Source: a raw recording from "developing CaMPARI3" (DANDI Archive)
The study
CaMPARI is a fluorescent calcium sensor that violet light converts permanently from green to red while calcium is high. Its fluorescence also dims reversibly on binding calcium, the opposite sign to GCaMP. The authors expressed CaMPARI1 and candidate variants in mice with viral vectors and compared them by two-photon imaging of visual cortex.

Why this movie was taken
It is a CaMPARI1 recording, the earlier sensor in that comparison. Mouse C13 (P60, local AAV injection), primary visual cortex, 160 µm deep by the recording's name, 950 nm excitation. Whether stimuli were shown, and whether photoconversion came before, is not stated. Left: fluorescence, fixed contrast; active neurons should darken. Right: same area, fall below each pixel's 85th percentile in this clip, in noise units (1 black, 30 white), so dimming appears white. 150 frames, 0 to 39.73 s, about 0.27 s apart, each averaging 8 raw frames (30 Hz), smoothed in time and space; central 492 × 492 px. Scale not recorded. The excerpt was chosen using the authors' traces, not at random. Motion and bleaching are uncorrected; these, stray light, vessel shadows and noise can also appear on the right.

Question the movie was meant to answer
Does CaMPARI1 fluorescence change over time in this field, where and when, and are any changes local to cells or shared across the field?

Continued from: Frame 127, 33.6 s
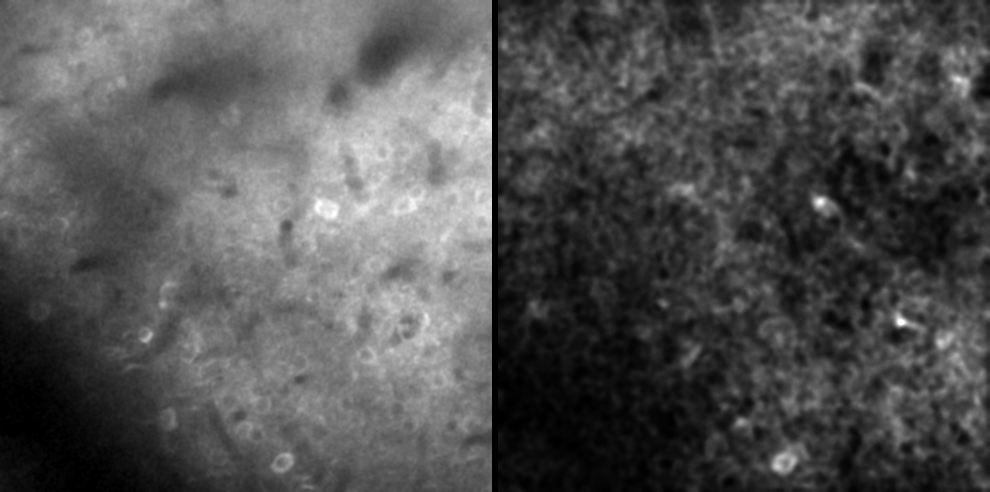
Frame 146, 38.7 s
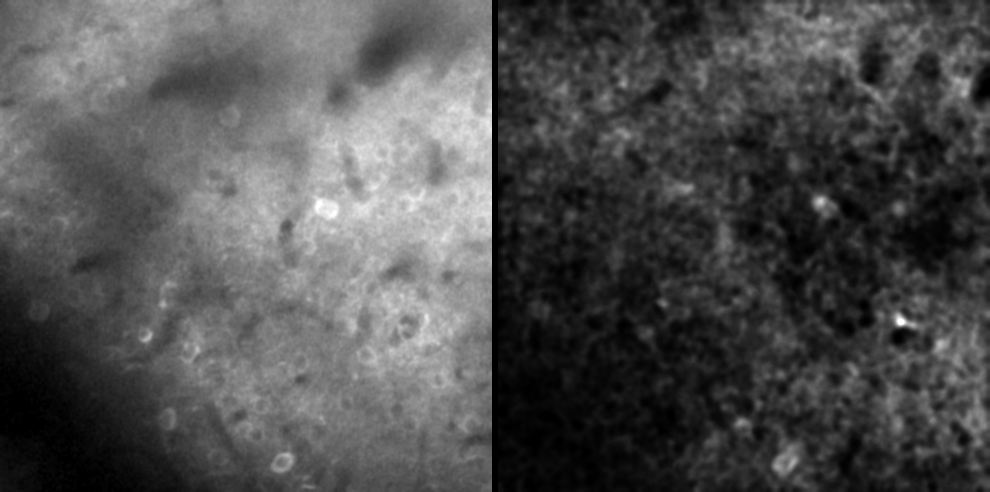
The third response peaks near 35 s and then clears, and one neuron in the lower-left group gives the clearest response confined to it. Its ring deepens until 34.4–35.2 s, almost 7% below its surroundings, loses about a third of its contrast, and is back level with them by about 37 s, its original outline restored. The ring shape survives the dip, nearby rings do not change with it, and nothing beside it brightens, so a calcium transient explains it better than displacement. In the first two responses it merely followed the neuropil.

Central and left neuropil recovers gradually from about 36 s; the upper edge and lower right lag. The bottom ring eases after 36.3 s. The saturated body fades from about 37 s, while the faint cell beside the dark corner and the low ring, both weaker participants this time, regain brightness. Three falls on the same 12 s clock therefore recruit an overlapping but changing set of cells.

To the right of the saturated body, a neighbouring ring blurs and dims by 38.7 s, after the shared response has begun to clear. Displacement or a late, separate calcium rise could cause this. The thin edge in the right-hand cluster persists beside growing relative brightening, which still suggests slow drift.

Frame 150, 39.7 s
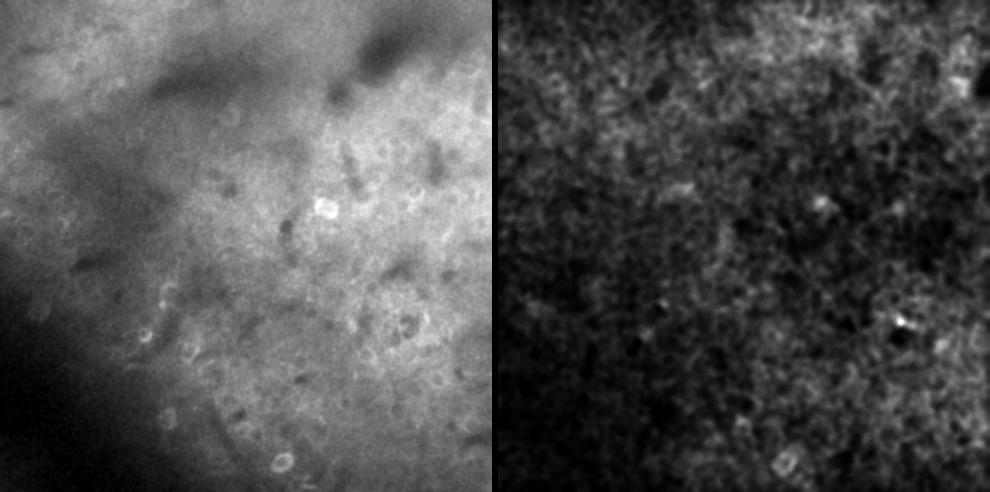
The tissue changes little in this last second, so recovery from the third response is still incomplete. Upper-edge and lower-right neuropil stay weakly dim, and the saturated body and bottom ring ease only slightly. The neighbouring ring right of the saturated body holds its dimming, perhaps deepening a little. A patch near the upper right edge strengthens slightly, but it sits beside an area of relative brightening, the pairing expected from displaced tissue rather than calcium.

Over the clip, CaMPARI1 fluorescence falls three times across neuropil and somata, fastest at 8.7, 20.4 and 32.1 s, on top of a steady overall loss of roughly a tenth that bleaching or drift could explain. Recordings from other mice keep the same 12 s clock, so the falls are most likely responses to a repeated stimulus, although none is documented for this run. Individual neurons then add dimming of their own in one, two or all three cycles. Haemodynamic light absorption and small movements probably contribute to the shared part, and slow drift explains a few edges. The stimulus record, with a calcium-insensitive reference, would be needed to separate these shares.

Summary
Spiking neurons admit calcium, which binds calmodulin in CaMPARI1 and reversibly dims the sensor until calcium is cleared. The sensor fills the cytoplasm of cortical neurons, so somata appear as rings with dark nuclei, while neuropil pools dendrites and axons from many cells.

Two small spots dimmed between about 2.7 and 7.5 s, while the field as a whole lost about 3%. Neuropil and many somata then dimmed together three times: from about 8 s, strongest at 12 s; from 19.6 s, strongest at 21.6–24 s; and from 31.3 s, strongest near 35 s. Each dip took a further 3–6% from most of the field. The second fell within 2 s and recovered over many seconds, as rapid calcium entry and slow sensor release would produce. Several cells dimmed more than their surroundings and then recovered their outlines. Recovery was less complete each time, which bleaching or lasting drift could explain.

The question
Yes: CaMPARI1 fluorescence changes over time, both across the field and within cells. The shared falls are fastest at 8.7, 20.4 and 32.1 s. Other recordings in this dataset, including other mice and one run with visual stimulation, fall on the same 12 s clock, so a repeated stimulus is the likely cause, although none is documented here. Almost no tissue brightens as the rest dims, which argues against depth movement as the main explanation. Haemodynamic absorption may supply part of the shared dimming, since gratings also dim plain GFP in V1 (PMC12119086).

Local changes ride on this. A small dark-centred cell in the lower field responds only in the first cycle (strongest 10.4–10.9 s). A compact lower-right cell and a weakly labelled ring below the saturated body respond in the second (20.8–24 s), and a ring in the lower-left group in the third (34.4–35.2 s). The bottom ring exceeds the neuropil clearly in the second and third. The low ring, the faint cell beside the dark corner and the saturated body dim in all three, where small movements may add. Calcium activity in these neurons is therefore likely, but not proven without a stimulus record or a calcium-insensitive reference. The right-hand cluster's thin edge pairs dimming with adjacent brightening and probably marks slow drift.

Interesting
1. The falls keep a 12 s clock shared by different mice, so a spontaneous vascular rhythm within one brain is an unlikely pacemaker. A related CaMPARI study used 4 s gratings with 4 or 8 s of grey (PMC9871923), and falls near 8, 20 and 32 s would fit 8 s of grey followed by 4 s of grating. Confidence is high for external timing and moderate for gratings. The stimulus log, or a run with a blank screen, would test it.

2. Different neurons stand out in different cycles, each dimming about 6–10% below its surroundings for a few seconds. Direction-tuned cells would do this if the grating direction changed between trials, but that is a guess. Confidence is moderate for calcium in single cells and low for tuning. Averaging repeats of each direction over the full recording would show it.

3. The saturated body looks solid at 0.0 s but shows a dark interior once dimming brings it below saturation, as at 13.9 s. Its nucleus probably still excludes the sensor, which argues against reading it as a filled, unhealthy cell. Confidence is moderate, because saturation obscures it. A lower-gain depth stack with a nuclear stain would show this.

